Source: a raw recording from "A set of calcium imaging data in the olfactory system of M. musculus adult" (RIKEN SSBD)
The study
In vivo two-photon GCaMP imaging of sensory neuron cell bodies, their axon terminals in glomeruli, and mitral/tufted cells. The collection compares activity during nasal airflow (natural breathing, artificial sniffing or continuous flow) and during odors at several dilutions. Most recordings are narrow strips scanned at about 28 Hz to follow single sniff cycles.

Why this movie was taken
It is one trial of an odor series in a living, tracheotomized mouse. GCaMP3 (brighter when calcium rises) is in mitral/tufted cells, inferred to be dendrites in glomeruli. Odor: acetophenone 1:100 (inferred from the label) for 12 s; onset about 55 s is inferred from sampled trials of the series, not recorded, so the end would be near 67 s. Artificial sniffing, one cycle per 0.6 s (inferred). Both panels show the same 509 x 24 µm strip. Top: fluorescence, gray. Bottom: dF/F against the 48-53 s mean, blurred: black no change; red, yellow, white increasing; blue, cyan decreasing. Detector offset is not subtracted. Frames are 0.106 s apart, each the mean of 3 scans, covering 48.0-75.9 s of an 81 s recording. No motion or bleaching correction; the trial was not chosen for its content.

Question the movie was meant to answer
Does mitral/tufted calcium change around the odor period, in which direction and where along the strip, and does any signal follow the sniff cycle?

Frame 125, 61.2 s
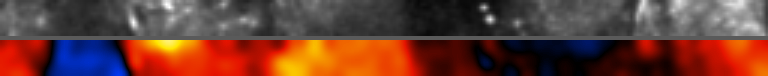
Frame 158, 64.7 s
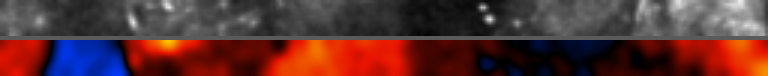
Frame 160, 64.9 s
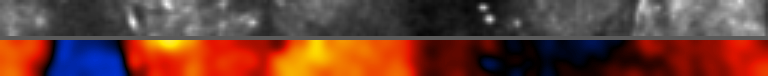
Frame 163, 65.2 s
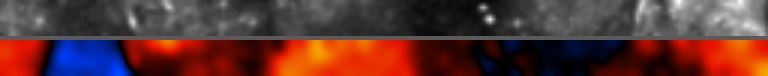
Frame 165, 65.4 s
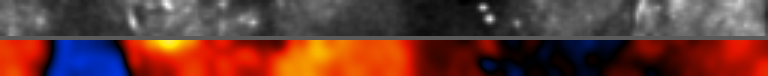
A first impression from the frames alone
One of the first and strongest responders reverses to a deep, lasting calcium low and loses its airflow pulses for at least 8 s after odor. Seen: the patch rises at 55.0 s to about +90%, collapses within about 2-3 s while its neighbors stay excited, sits near -16% during odor and near -21% afterward, with stable borders and no airflow pulse, although it carried 4-6% pulses before odor. The low deepens at 67.1-67.5 s, just as excitation fails elsewhere, as if a little odor drive had been partly offsetting it. The notes report the same sequence in three other trials. Established: sensory neurons adapt, GABA-B and D2 receptors reduce their release, and mechanosensitivity uses the same transduction cascade as odor. Inference: these axons may carry a high-affinity acetophenone receptor, and at 1:100 their neurons may desensitize or enter depolarization block so fully that they lose their airflow response too. The glomerulus would then report odor by going silent. Lasting inhibition of the tufts is the main alternative.

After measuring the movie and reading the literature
After an odor, one glomerulus goes quiet
In four of four recordings of the same small processing unit in a mouse's smell center, a strong odor caused an early burst that ended within seconds, and for at least eight seconds after the odor the unit stayed below its resting level with no detectable response to air flowing through the nose; the cause is untested.

What cannot be settled comes first. Only mitral/tufted calcium was imaged, in one patch of one field with one odor strength, so nothing here tests whether the sensory axons fall silent. The test that was possible, comparing pulses at matched baseline, did not separate lost airflow input from an indicator that becomes insensitive at low calcium.

What is seen holds in 4 of 4 trials. A patch about 50 um wide, presumably one glomerulus, is among the first to respond near 55 s. It loses half of its peak in 1.0-1.4 s, crosses baseline at 58-60 s and stays low through the odor while its neighbors pulse. After the odor it sits 33-42% below baseline on the gray scale (20-27% on the color scale), with no clear recovery by 76 s. Pulses of 3-6% before odor are replaced afterward by values at the noise level, although an injected 1% pulse is detected. Each later trial starts with pulses present, so the state reverses.

Drift, defocus and processing are unlikely causes of the low: borders and fine texture are stable, the change is in the gray panel, and the averaging leaves 5-6 samples per sniff. Blood absorption is not formally excluded.

Several measurements narrow the first account. A weak rhythm during odor looks like spill from the flanks. Once that share is subtracted, the extra drop at 67 s vanishes in 3 of 4 trials and shrinks in the fourth, so it is poor evidence for residual odor drive. Pulses shrink in step with baseline. And the patch is not alone: the left edge dips and loses pulses in 4 of 4 trials, recovering mostly in 3, while the broad patch loses most of its pulses in 3 of 4. Depth and failure to recover are what distinguish this patch.

Loss of sensory drive (about 45%) and lasting inhibition (about 40%) are nearly balanced. Mitral/tufted suppression usually comes with reduced glutamate (PMC8059884), and habituation after prolonged odor was placed in the periphery (PMC4585128). But suppression persisted under GABA-B block and was eliminated by glutamate receptor block (PMC8578712), and silencing by depolarization was shown in neurons lacking OMP (PMC7198493).

The nearest opened paper, PMC8059884, already describes biphasic glomeruli and weaker sniff coupling at high concentration. What remains is the missing clean-air pulse for at least 8 s after odor. The probable source, Iwata and colleagues 2017, was not readable and may plot these traces. Imaging the sensory axons of this glomerulus for minutes across dilutions would decide.

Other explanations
1. Lasting circuit inhibition or afterhyperpolarization of the tufts, about 40%. For: the low develops while neighbors fire; PMC8578712. Against: it holds flat for 8 s after the neighbors' excitation ends; PMC8059884.
2. Presynaptic GABA-B or D2 inhibition of release, about 8%, counted apart from the 45%. Against: suppression persisted under a GABA-B blocker; D2 not tested there.
3. GCaMP3 hides pulses at low resting calcium. Not a cause of the low; about 50% likely to explain part of the pulse loss. For: left-edge pulses fall from 9.5% above baseline to 2.5% at -20 to -30%, and patch pulses shrink in step with its baseline. Against as the whole cause: patch pulses fall to about 0.6%, but at a deeper baseline (-30 to -50%), so the two were not matched.
4. Artefact (focus, drift, bleaching, blood absorption, display), about 5%. Against: one sharply bordered area in 4 of 4 trials, preserved texture, little drift, adjacent flank near 0 after odor. Bright blobs in trial 11 changed -4% on average but reached -11% at 75-76 s, so a small late focus change is possible. Blood absorption is not formally excluded.
Processing: the low could not come from averaging, since it is in the gray panel, not only in the baseline-referenced color map. Three-scan means leave 5-6 samples per sniff cycle, enough to see the pulses before odor in the same patch. Averaging, blur and optical spill do account for the apparent rhythm during odor and most of the 67 s step. The excerpt ends at 75.9 s, so recovery time is unknown.

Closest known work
Nearest: PMC8059884 (opened, passages): glutamate onto mitral/tufted tufts; adapting, suppressed and biphasic glomeruli (biphasic 3.5% of pairs), more adaptation and less inhalation coupling at higher concentration, calcium and glutamate agree. Same: excitation turning to suppression and loss of coupling. Left as new: in one glomerulus, no detectable clean-air pulse for at least 8 s after the odor ends; not described in the passages read.
PMC4585128 (opened, passages): after 30 s odor, glomerular odor responses fall to 70% at 1 min and recover by about 6 min, attributed to the periphery. Tests odor responses, not resting level or airflow pulses.
PMC7198493 (opened, passages): OMP-lacking sensory neurons silenced by odor and by mechanical puffs; mutant neurons, not bulb.
PMC8578712 (opened, passages): suppression survives GABA-B block; main support for the inhibition rival.
PMC6597857 (opened, passages): inhalation-linked suppression, including by clean air; 9.5% of superficial tufted cells respond to clean air.
PMC3578271 (opened, passages): odor-inhibited juxtaglomerular neurons resume firing rapidly at offset, unlike this patch.
PMC7378796 (opened, passages): sniff-locking without odor; cites Iwata 2017.
PMC13116878 (opened, passages): resting glomerular activity driven partly by airflow.

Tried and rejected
Unshifted ROIs in trials 13-15 suggested the during-odor low was unique to trial 11; rejected after the 30-33 px shift was found, and aligned ROIs agree in 4 of 4. Focus and drift rejected as main causes. Failure to detect pulses rejected down to about 1% of F0. Own rhythm of the patch during odor set aside as probable spill. The 67 s drop as a sign of residual odor drive rejected in 3 of 4 trials and weakened in trial 11. Uniqueness of the post-odor dip and pulse loss rejected (left edge 4 of 4, broad patch 3 of 4). Matched-baseline test tried, inconclusive. No open copy of the source paper.

